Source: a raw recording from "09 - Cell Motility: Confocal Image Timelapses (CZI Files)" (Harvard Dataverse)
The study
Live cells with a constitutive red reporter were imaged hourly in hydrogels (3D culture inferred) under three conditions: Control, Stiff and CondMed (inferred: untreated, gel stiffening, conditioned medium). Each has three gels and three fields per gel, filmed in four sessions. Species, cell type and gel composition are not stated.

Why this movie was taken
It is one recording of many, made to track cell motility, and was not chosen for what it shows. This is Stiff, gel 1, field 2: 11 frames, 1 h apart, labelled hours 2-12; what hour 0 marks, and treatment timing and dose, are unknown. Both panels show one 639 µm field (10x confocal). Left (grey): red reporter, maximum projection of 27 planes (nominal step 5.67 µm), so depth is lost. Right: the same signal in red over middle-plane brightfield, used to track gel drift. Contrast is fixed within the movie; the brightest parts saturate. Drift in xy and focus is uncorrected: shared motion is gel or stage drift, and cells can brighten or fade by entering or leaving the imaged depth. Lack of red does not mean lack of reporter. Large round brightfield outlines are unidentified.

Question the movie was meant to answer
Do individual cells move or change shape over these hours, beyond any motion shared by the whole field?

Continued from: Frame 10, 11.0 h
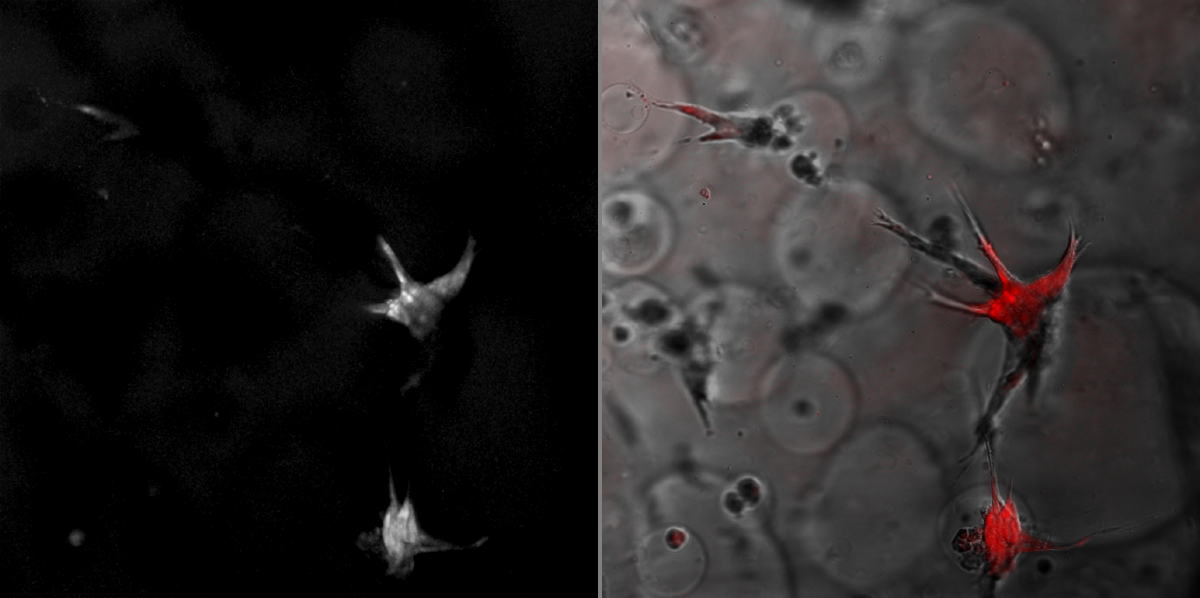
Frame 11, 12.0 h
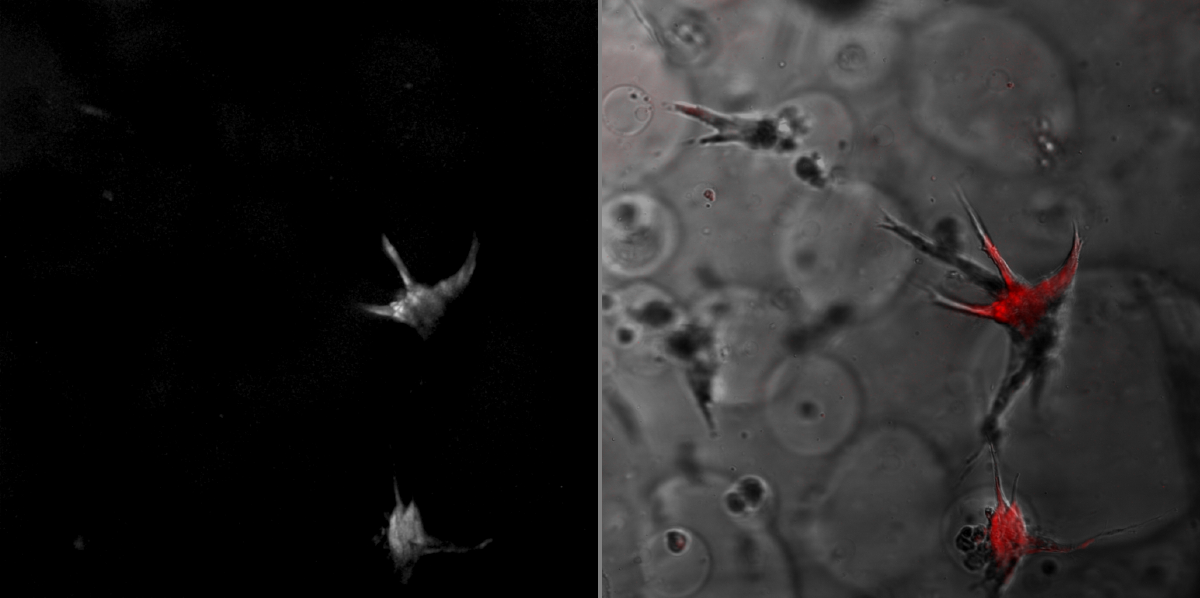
The spread cells hold their positions through the last hour, moving only with about 4 µm of shared drift. The large body's upper-right process carries a thinner, dimmer band of reporter, but its tip stays put, so it has not clearly retracted. The process toward the spindle cell loses its last visible reporter while its blurred brightfield form still bridges the gap, which fits a second cell that has left the imaged depth; its fate is not reported. The upper-left taper and the granular body beside the lower cell also fade. Background haze falls too, so this hour's fading adds little evidence for death.

At lower left, the round cell stops within its outline after the large shift at 11 h and keeps only a small reporter patch. It has not repolarized, so sustained crawling looks still less likely.

Over these hours, one spread cell extends and loses a long process while the spread bodies stay anchored. Compact cells shift without lasting direction. In other 3D matrices local rigidity stabilizes adhesions (PMC4643399), so stiffness may favour this anchoring, but one field cannot show that.

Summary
One spread cell extends and loses a long process, while all the spread bodies stay anchored. In other gels, actin extends such processes, integrins grip and myosin pulls (PMC10605924). Here the large body's lower-right process grew about 40 µm from 2 to 3 h, swung sideways by a little over 20° by 4 h, was thin at 5 h, and its long branch was gone by 6 h. A short blurred branch from the same base remained. The adjacent granular body moved inward with that loss, so withdrawal is likely. Most other processes kept their brightfield form.

At lower left a compact cell crept along the wall of its round outline, was wedge-shaped with a trailing thread at 7 h, round by 8 h, and kept shifting without lasting direction until 11 h. A nearby pair of compact cells turned about each other.

From about 6 h, cells that go dark also blur in brightfield, while the lower cell and the arms that come into focus brighten. One other stiff field and one control field that stayed in focus kept most of their reporter. Progressive focus drift is therefore the simplest shared explanation for much of the reporter change, and nothing here reports leakage or death.

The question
Partly answered. Some cells do change shape beyond shared drift: the lower-right process at 3-6 h (long strand still visible at 5 h, absent at 6 h) is the best evidence. The compact lower-left cell changes both position and shape. It moves about 27 µm from 6 to 7 h, 13-14 µm in each of the next two hours and 37 µm from 10 to 11 h, yet ends only about 30 µm from where it began. The thread at 7 h favours adhesion then; later, rolling or floating could move it, and hourly frames leave its identity slightly uncertain. The large body, spindle cell and lower cell show no clear migration: from 2 to 12 h they move with the roughly 20 µm net drift of the round outlines. Motion in depth cannot be judged, later reporter changes are poor evidence of reshaping, and this field alone cannot show an effect of stiffness.

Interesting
The large body may be two overlapping cells. By 12 h a three-armed cell, sharp in brightfield, keeps its reporter, while a dark, blurred structure crosses beneath or above it, joining the upper-left and lower processes. I am moderately confident; individual z-planes and nuclear and membrane labels would separate two depths from one cell losing reporter.

Compact and granular cells often sit within round outlines; the lower-left cell stays in one throughout, and the long process projected within the largest. Background haze is more than twice as bright inside some outlines as around them, so they are probably distinct compartments. These may be fluid pores that permit movement but offer little grip. Confidence is low to moderate, since the projection hides depth; labelling the gel and adding tracer beads would test it.

The lower-right process thinned before its long branch vanished, and the granular body moved inward with it. This suggests exploration, failed adhesion and a tensile link. I am moderately confident of withdrawal, less so of the mechanism; faster z-stacks with an actin label, gel beads and myosin inhibition would test it.

